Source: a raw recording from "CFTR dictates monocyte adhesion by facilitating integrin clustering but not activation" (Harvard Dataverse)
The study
The authors ask whether and how CFTR, the channel mutated in cystic fibrosis, affects monocyte adhesion and the integrins involved. Flow-chamber recordings were made on three days, with or without the chemokine CCL2 and with 0, 10 or 50 µM CFTR inhibitor.

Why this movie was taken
It is one field of many, recorded so that conditions could be compared. Here there is no CCL2 (inferred from the folder label) and 10 µM inhibitor (compound and timing not recorded). The monocytes' source is not recorded for this assay. The paper describes a coating of P-selectin and ICAM-1. One greyscale transmitted-light panel with DIC-like relief; no fluorescence, and integrins are not labelled. Dark bands at top and bottom appear to be channel walls. Flow is right to left (inferred from motion); shear stress and time since perfusion began are unknown. 30 raw frames, 0.1 s apart (inferred), 0 to 2.9 s; 512 x 512 px, about 0.97 µm per pixel (inferred). Fixed contrast, no registration. 'Adherence' is the assay name, not a description of each cell; density differs between fields.

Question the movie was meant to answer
How do monocytes given this inhibitor dose without CCL2 behave on the coated surface under flow?

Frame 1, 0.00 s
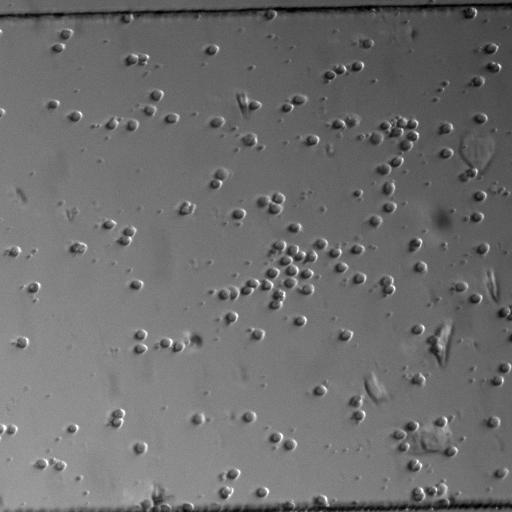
Monocytes leave the blood by first catching the vessel wall and then holding on. P-selectin binds PSGL-1 on their microvilli through bonds that form and break quickly, so flow pushes the cell along in a roll. ICAM-1 offers a firmer grip to β2 integrins such as LFA-1 and Mac-1, but these bind weakly until signals, classically from a chemokine such as CCL2, switch them to high affinity. Here the coated floor supplies both ligands without CCL2, and the cells received 10 µM CFTR inhibitor, so the test is how firmly they hold when the chemokine push is missing and CFTR is probably impaired.

Well over a hundred monocytes already lie in the focal plane of the floor, scattered singly, in pairs and in one loose central group. Most are compact and round, roughly 12 µm across, with no broad lamellipodia, so they have not spread or polarised as crawling monocytes do. The grouping may reflect cells captured by neighbours, patchy coating or simple settling. The small particles could be platelets or debris, and the large flat shapes cannot be identified. A still frame cannot separate arrested cells from slow rollers; displacement along the flow will.

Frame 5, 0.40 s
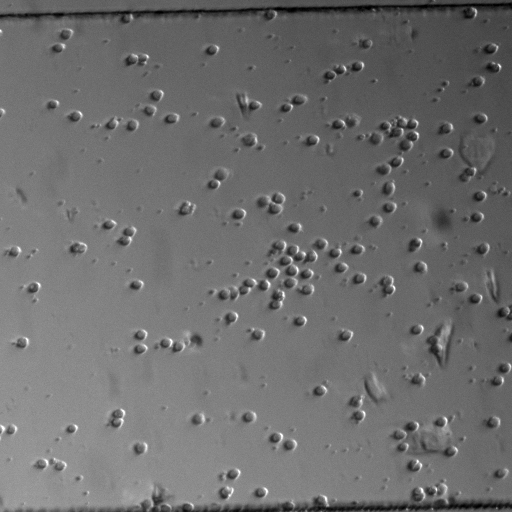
The population splits into two behaviours: most monocytes are held in place, while a minority creep downstream while still on the floor. At the downstream edge of the central group, three cells each advance 2–3 µm while their neighbours stay put, and by 0.4 s the leading one is closing on a held pair. The cell at the tip of the large flat shape upstream, and one of a touching pair downstream, move less, about 1.5–2 µm, and a few isolated cells shift by about 1 µm. Because neighbours differ, the motion belongs to individual cells, not stage drift.

The trio averages roughly 6–8 µm/s and the other movers 2–5 µm/s. Such slow travel is probably rolling: P-selectin–PSGL-1 bonds break at the rear as new ones form ahead, braking the cell against the flow. Cell rotation is not resolved, so sliding remains possible.

The stationary majority shows that holding does not need added CCL2, but 0.4 s cannot distinguish firm β2-integrin arrest from a pause on selectin bonds. Without a control, none of this can be assigned to the inhibitor.

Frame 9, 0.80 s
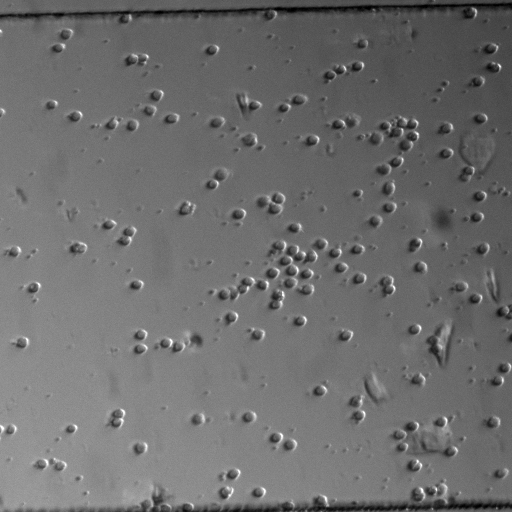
Creeping monocytes now differ in what resists them, and neighbours may matter as well as the floor. The trio's leading cell meets a held pair at about 0.4–0.5 s, and the trio then advances only about 1.5 µm, roughly half its earlier speed. The timing suggests that the pair partly blocks it, though new bonds could also brake it. An isolated cell near one side wall covers over 3 µm and several other lone cells about 2 µm, or 5–9 µm/s. The cell at the tip of the large flat shape keeps an almost unchanged pace.

An out-of-focus cell streams along the other side wall between 0.6 and 0.8 s at about 1.6 mm/s without catching. Flow is therefore running, and the creeping cells are braked several-hundredfold.

Continued slow travel fits a constantly renewed tether. Neutrophils stop on P-selectin for 0.4–0.8 s on average, and PSGL-1 can activate nearby β2 integrins within that time (PMC9692129). The stationary cells may therefore rely on several selectin bonds, locally activated integrins, or both, even without CCL2. I see no capture, detachment or spreading, and no inhibitor effect can be inferred.

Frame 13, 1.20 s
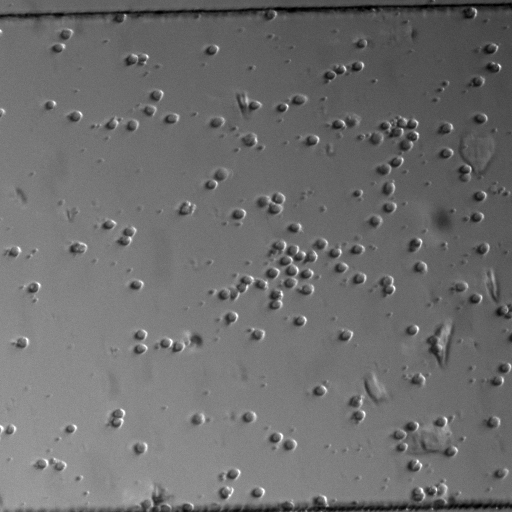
Individual monocytes change speed as their grip is remade, while most of the population still holds. The cell at the tip of the large flat shape, steady until now, advances about 3 µm, fastest near 1.0 s, as it slides past a touching cell that stays put. Release from that contact or from the flat shape's edge could explain the burst as well as broken selectin bonds.

A monocyte beside the channel wall moves furthest, nearly 5 µm and mostly after 0.9 s. Flow is normally slower next to a side wall, so weak or sparse bonds are likelier than stronger drag, though local coating could differ.

The trio now creeps only about 1 µm (2–3 µm/s). Its leading cell is against the held pair, and the chain begins to swing across the flow around that contact, as expected of a group held back at one end. In the central group, a speckled cell slips about 1.5 µm against its stationary partner, mostly after 1.0 s, so contact with a held cell does not fix it in place.

No mover clearly lets go, and stationary cells remain round, without visible spreading.

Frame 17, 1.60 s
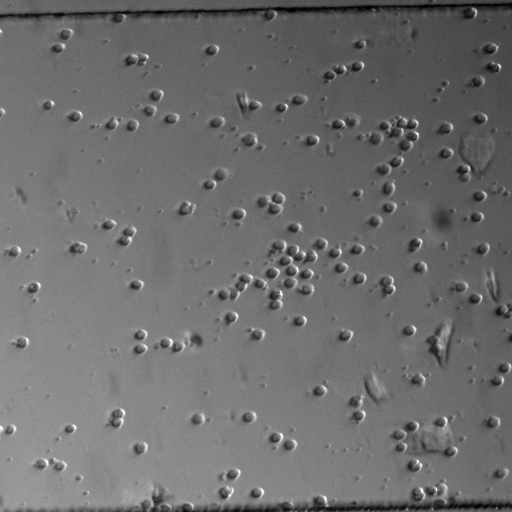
The rolling minority keeps its braking contact with the floor, but the fastest cell is now a different one. A lone monocyte just downstream of a spindle-shaped structure advances nearly 3 µm (about 7 µm/s) in uneven steps. The monocyte beside the channel wall, the previous leader, gains only about 1 µm. That makes its earlier move look more like a brief lurch than lasting weak attachment from a poorly coated area.

The cell at the tip of the large flat shape slows to about 3 µm/s, and the trio stays slow at 2–3 µm/s with its leading cell against the held pair. Speed that rises and falls within single cells fits a small, fluctuating number of selectin bonds, although contact with neighbours also contributes for the trio.

Between 1.4 and 1.5 s, two out-of-focus cells stream past at roughly 3 mm/s and neither catches, so drag on the floor-bound cells continues.

No mover clearly converts to lasting arrest, which would have hinted at integrins engaging, and none clearly detaches. Most monocytes have now held for 1.6 s, which makes support by one short-lived bond less likely but does not show which receptors hold them.

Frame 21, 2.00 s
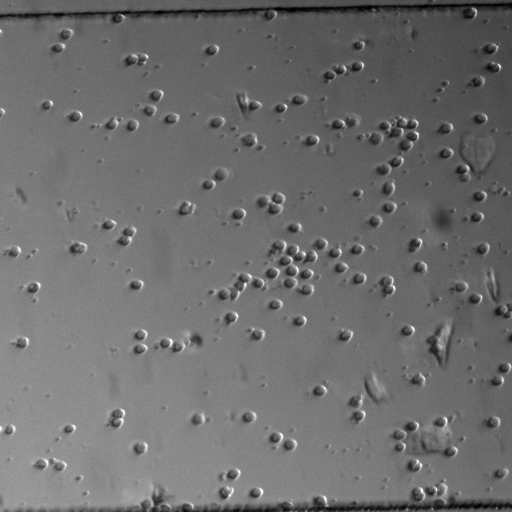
The first clear release shows a monocyte creeping and then losing its grip abruptly. On the downstream side of the central group, the speckled cell had slipped about 3 µm by 1.6 s and slips another half micrometre or so by 1.70 s. At 1.80 s it smears about 50 µm downstream from its old place, and at 1.90 s a faint streak on the same line runs more than 200 µm to the edge of view. It has therefore very probably been swept into the stream at about 2 mm/s. Its partner does not move, so a general surge in drag is unlikely.

Slow slip before sudden release fits a dwindling number of load-bearing bonds, as expected if β2 integrins were not holding it firmly. I see no cell approaching along the same line beforehand, so a collision near the floor is unlikely, although one higher in the stream could be missed. Its speckled surface could mean attached particles or damage.

Another cell streams past near a side wall without catching. The rollers, including the trio, continue at about 2–4 µm/s. Nearly all stationary cells hold, and one loss cannot be attributed to the inhibitor.

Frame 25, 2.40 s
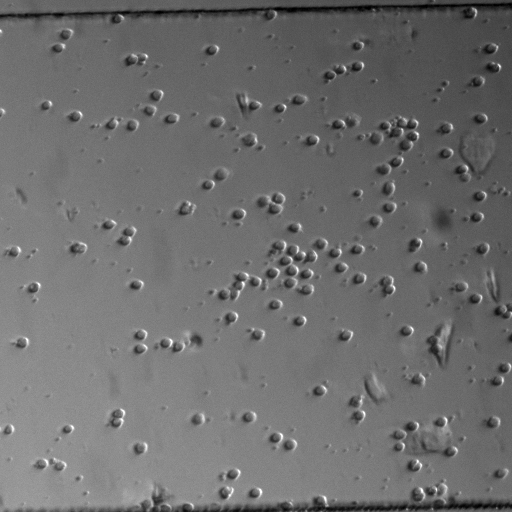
Rolling continues without another clear monocyte release, so the earlier loss still looks like an isolated failure of grip and not the start of general detachment. The trio at the edge of the central group speeds up again, advancing 2–3 µm (5–7 µm/s), while the held pair downstream stays put. Its leading cell still touches the pair and the cell riding on it swings around that contact. The trailing cell gains on them, closing part of its gap. Two cells move as a touching unit, but the third need not be linked and could simply meet similar drag and ligand density.

As the trailing cell leaves, small particles at its rear stay fixed to the floor. They could be platelets, debris it was resting on, or fragments it left behind. Another small particle is being covered by the trio's advancing edge.

Several lone cells, including the former leaders beside the channel wall and downstream of the spindle-shaped structure, gain only about 1 µm. Such slow travel fits selectin bonds being renewed, though intermediate-affinity β2 integrins could add braking.

Most monocytes have held for 2.4 s and remain round, so retention is well supported, but integrin-dependent arrest is not established.

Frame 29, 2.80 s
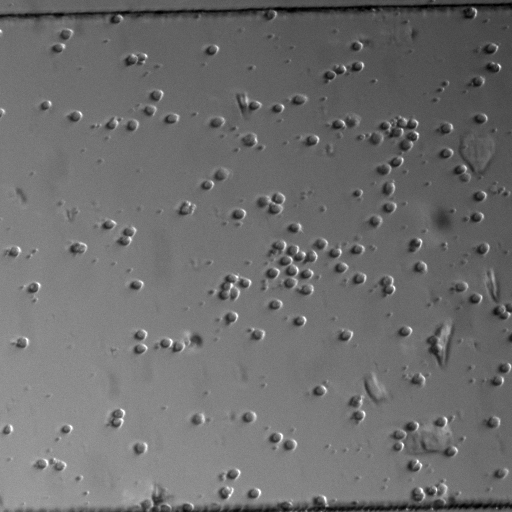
Rolling can give way to a sudden partial loss of grip that is then briefly checked. The trio at the edge of the central group is already speeding up, covering 2–3 µm by 2.60 s (about 12 µm/s), then jumps roughly 8–10 µm by 2.80 s. All three blur at 2.70 s, as expected from motion during the exposure, although a brief lift is possible. They are sharp again at 2.80 s, so they have almost stopped, with the leading cell past the first cell of the held pair and against the second.

The pair holds throughout, so a general flow surge is unlikely. The jump follows the leading cell's slide around the pair, so loss of that obstruction may have freed the chain. Moving together with little change in spacing favours mechanical linkage, though shared obstruction could produce it too. If they share load, losing a few selectin bonds could release them together. New P-selectin bonds, or lodging against the second held cell, could have slowed them.

Among other rollers, one distant lone cell makes a 2 µm burst while most gain about 1 µm or less, and nearly all stationary cells hold. Whether the trio has stopped for good is unknown, and no inhibitor effect can be inferred.

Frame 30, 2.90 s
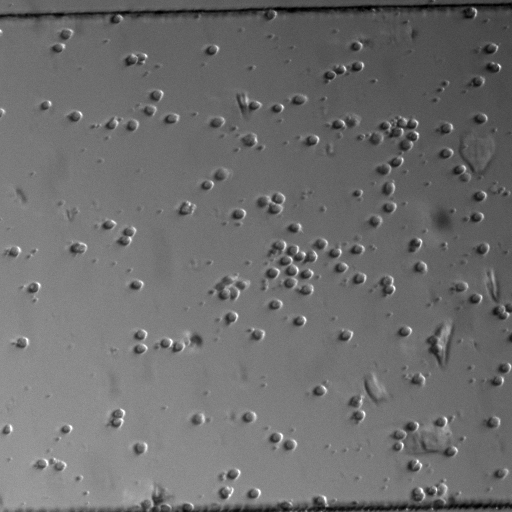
The trio's renewed grip fails almost at once: over the last 0.1 s the three monocytes move another 3–5 µm downstream, roughly 30–50 µm/s, far faster than their earlier creep. All three blur again while the held pair beside them stays sharp and still. Motion during the exposure is enough to explain the blur, so lifting off the floor is possible but not shown. The leading cell moves fastest and slides past the second held cell, so lodging there gave at most a momentary catch. Moving together again is consistent with mechanical linkage, with shared drag overloading too few selectin bonds, although all three could also be losing the same support from the pair. The recording ends before showing whether they detach or recapture.

Elsewhere nearly all monocytes hold. Without added CCL2, most stay round and in place for 2.9 s, a minority creep, one is swept away, and a trio slips abruptly. That shows retention of varying strength, not β2-integrin arrest, and judging CFTR's role needs many matched 0 µM fields.

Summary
P-selectin can hold monocytes through short-lived PSGL-1 bonds, while β2 integrins can grip ICAM-1 more firmly once activated. From 0 to 2.9 s, most monocytes stayed round and fixed. Roughly one in ten crept downstream. Lone movers covered about 5–13 µm, averaging 2–4.5 µm/s with changes of speed, which fits rolling on a few renewed bonds, although rotation was not resolved. The cell beside the channel wall made nearly half its advance between 0.8 and 1.2 s and then slowed. A few cells streamed past at 1.6–3 mm/s without catching, so the creeping cells were strongly braked.

A speckled cell in the central group crept about 3.5 µm, then was swept off between 1.7 and 1.9 s. The trio at that group's edge slowed on meeting a held pair, swung around it, then surged past from about 2.6 s. No capture or spreading was clear.

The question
Partly. At this dose and without added CCL2, most monocytes remain on the coated floor under flow, a minority roll slowly, and few lose their grip. Comparing 0.00 with 2.90 s shows who held and who moved; 1.70 to 1.90 s brackets the one release, and 2.40 to 2.90 s shows the trio's surge.

The movie does not show whether held cells use activated β2 integrins, several selectin bonds or both. In neutrophils, PSGL-1 binding to P-selectin can activate nearby β2 integrins in under a second (PMC9692129), so lack of CCL2 does not exclude them. It cannot reveal the inhibitor's effect alone: the share creeping at least 2 µm in 2.1 s ranged from about 10 to 70% across four fields at this dose, and was about 30–45% in two fields without inhibitor. Many fields per dose, at known shear and time, are needed.

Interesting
1. The trio slows, pivots and surges around a held pair. Adherent neighbours may block a rolling monocyte until it slides past, and touching cells may share load. Joint movement is clear; linkage is only probable. High-speed imaging, and blocking PSGL-1 or L-selectin, which can link leukocytes, would test it.

2. Holding varies widely between fields of one condition, from mostly fixed here to mostly creeping in another. Patchy coating, local shear or time since perfusion began could cause this. The variation is clear, its cause is not. Imaging labelled P-selectin and ICAM-1 while recording fields in a timed order would test it.

3. The speckled cell crept before being swept away, so slow slip may precede release. With one cell, and possible attached particles or damage, confidence is low. Longer tracking with a viability dye and platelet marker, under β2-integrin or P-selectin blockade, would show whether slip predicts loss and which bonds limit it.

